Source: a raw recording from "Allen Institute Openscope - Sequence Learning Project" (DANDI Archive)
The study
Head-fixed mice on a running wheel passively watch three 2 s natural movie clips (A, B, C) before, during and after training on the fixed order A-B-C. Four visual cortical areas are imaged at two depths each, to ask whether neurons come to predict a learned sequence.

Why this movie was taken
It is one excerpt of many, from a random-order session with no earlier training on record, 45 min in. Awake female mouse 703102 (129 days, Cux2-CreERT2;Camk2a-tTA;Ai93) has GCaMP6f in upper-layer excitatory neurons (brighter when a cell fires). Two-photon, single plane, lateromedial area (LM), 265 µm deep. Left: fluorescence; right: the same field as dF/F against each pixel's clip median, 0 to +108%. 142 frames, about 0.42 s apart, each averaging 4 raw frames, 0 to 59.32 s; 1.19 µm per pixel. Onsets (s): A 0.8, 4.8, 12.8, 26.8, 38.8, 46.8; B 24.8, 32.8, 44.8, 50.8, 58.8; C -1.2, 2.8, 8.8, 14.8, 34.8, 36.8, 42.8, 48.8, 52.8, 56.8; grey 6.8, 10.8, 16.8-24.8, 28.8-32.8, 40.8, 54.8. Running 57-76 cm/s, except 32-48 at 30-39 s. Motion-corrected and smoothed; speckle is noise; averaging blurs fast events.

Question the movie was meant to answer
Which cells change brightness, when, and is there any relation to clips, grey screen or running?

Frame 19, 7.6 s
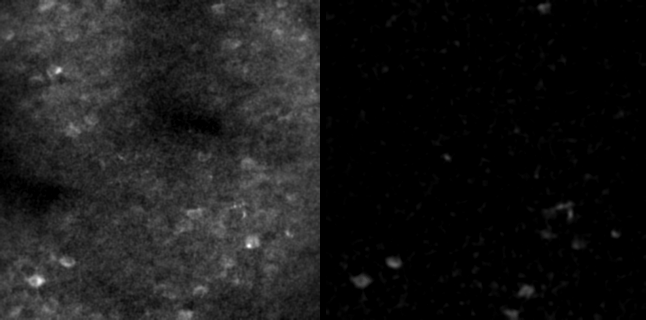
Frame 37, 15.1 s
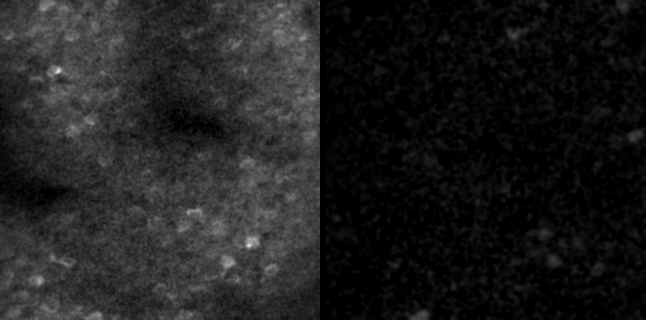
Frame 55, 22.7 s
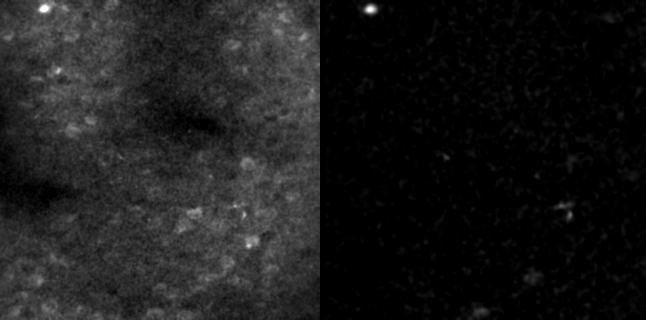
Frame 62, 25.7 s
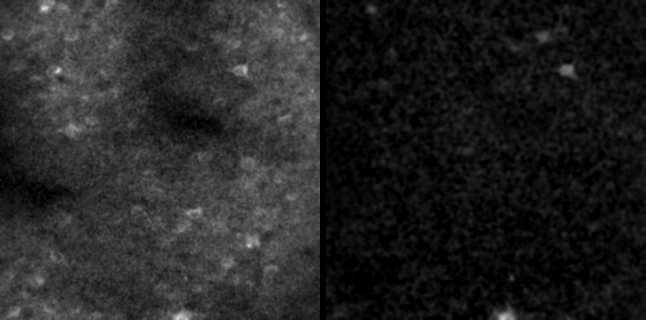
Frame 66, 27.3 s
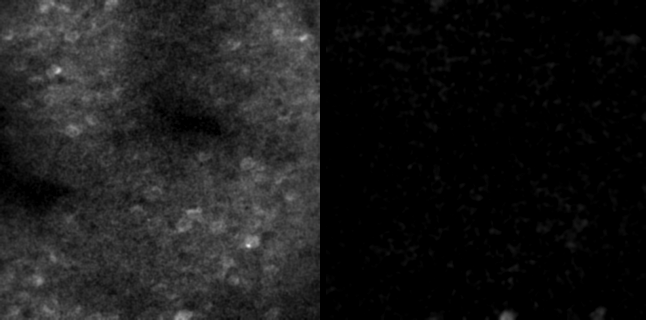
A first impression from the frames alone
A neurite and a distant spot light up together, repeatedly and only during grey. Seen: the thin segments brighten at 7.6, 11.8, 17.7, about 20, 22.7, 31.6, 42.5 and 56.4 s, all in grey, though not in a fixed phase. The small distant spot brightens in several of the same frames (7.6, 11.8, 22.7, 31.6 s, and near 42.1 s). No matching soma lights up in the plane. Inference: both may belong to one branching axon or neurite whose parent cell prefers grey, clip offset or low contrast. Grey fills about 20 of 59 s, so eight grey-only events are unlikely if the events were independent, although those within one grey block are not. This is the tightest stimulus link of any structure here.

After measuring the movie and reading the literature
A nerve fibre that fires only during grey
In one minute of recording from a running mouse, a beaded nerve fibre and several specks spread over about 0.28 mm of visual cortex flashed together eight times, and all eight flashes began and peaked while the screen was blank grey rather than showing a movie clip.

What could not be tested comes first: the cause of the firing, the origin of the fibre, and whether it stays grey-only outside this one minute. There is no contrast series, z-stack, paired plane or full session here, and the later LM movie of this mouse has no grey.

What is seen is clear. Thin segments brighten eight times, by 19-25%, and 8 of 8 events rise and peak in grey, in 8 of 10 grey screens. Apart from two decays running into the next clip, no clip frame exceeds 3.7%. The spot 149 µm away follows all eight, more than the first reader saw.

The same signal appears at nine sites spanning 283 µm. Seven of nine show all eight events, one seven, one five. The distant sites replicate in both halves of the clip; time-shifted templates find none. One soma control also produced many distant partners, but from a single burst, and they vanish in the other half; another kept two weaker partners. So correlation alone does not prove one cell. One site also fired once alone in a clip. Single frames show beads and no soma shares the signal. I infer one axon with its cell body elsewhere; a few synchronous axons remain possible.

It is not a light or motion artefact: the field is slightly darker in grey and shifts are at most 0.25 px. Four-frame averaging blurs the events but cannot restrict them to grey. Shuffled stimulus order gives p = 5e-6, about 1e-3 after allowing for 167 peaks. Taking one minute from about 65 could make a grey-preferring fibre look grey-only.

A pure clip-offset response is unlikely: three bursts fall in one 8 s grey run and delays vary from 0.35 to 2.3 s. Irregular firing silenced by patterned movies fits, as in suppressed-by-contrast or low-contrast cells. Luminance and running remain open.

Grey-preferring structures appear in 2 of 4 other movies with grey: the same mouse's AM, and one V1 structure in another mouse. Two are negative, one of them low in signal. In this LM field 0 of 21 well-active soma-sized structures are grey-only, but in AM 3 of 24 are, so this is not a general fibre-versus-soma rule.

The record does not mention it. The nearest opened paper, PMC7591255, reports low-contrast-preferring Cux2 cells in V1 with stronger low-contrast responses in running. What is left as new is one example in an axon-like arbor in LM.

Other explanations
1. Clip-offset response: not pure, since the bursts at 20 and 22.7 s come late in an 8 s grey run and first-burst latency ranges 0.35-2.3 s. 0.1.
2. Spontaneous or running-driven bursts silenced by clips: fits irregular timing; running is continuous and given as 3 s means only. Not excluded; may be the mechanism itself. 0.35 as a component.
3. Luminance preference: screen luminance not on record. 0.2.
4. Several synchronous axons: another grey-only structure (234,289), 8 of 8 events in grey but at different moments (r 0.28), shows grey structures are not all synchronous. 0.2.
5. Out-of-plane dendrites of one cell: span and isolated beads argue against, not traced. 0.15.
6. Crosstalk from a paired plane would change the fibre's depth, not its existence. Untestable here.
7. Motion, light leak, display or averaging: under 0.02. Averaging four raw frames blurs events and hides raw-rate order, but cannot confine them to grey; fixed display scaling cannot either. The authors' motion correction and the 0.9 px smoothing cannot link sites 150 µm apart. Excerpting could matter: one minute out of about 65 may make a merely grey-preferring fibre look grey-only; 0.3 that clip events would appear in the full session.
8. Chance pick: about 1e-3 after correction.

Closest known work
Nearest opened: PMC7591255 (Millman 2020, passages). Same: Cux2 L2/3 excitatory cells with GCaMP6f, many low-contrast-preferring, stronger low-contrast responses with running; cites 1-5% suppressed-by-contrast neurons. Differs: V1 somata, gratings, contrast series, blank as baseline. Left as new: an example in an axon-like arbor in LM, grey v natural clips.
PMC8918919 (passages): LP axons in V1 with grey blanks between gratings; matched passages report no grey-preferring axons.
PMC8572142 (abstract only): functional typing and arbor reconstruction of thalamic axons in V1.
PMC12488484 (abstract only): boutons of single corticostriatal axons; different circuit.
PMC3779894 (abstract only): V1 cells projecting to LM/AL; orientation and frequency tuning.
PMC13012721 (abstract only): V1-HVA channels from neurons' noise correlations.

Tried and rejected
Light leak, motion. Clip-offset locking. (91,312) and (234,289) as parts of the arbor. A soma in plane: two soma-sized blobs correlated in the first half only. Silence of the fibre in the later LM movie: mean r 0.006 at the same pixels, one pixel site reaching z 6.1; field alignment peaks near zero shift but cells did not obviously match, so not counted. 'Local somata never grey-only' as a general claim: rejected by AM. Running dependence: 3 of 3 running movies with grey show grey structures, 0 of 2 stationary do clearly, but mouse, area and signal differ; not claimed. AM beaded group: 4 of 5 events peak in grey, the fifth 0.1 s after.

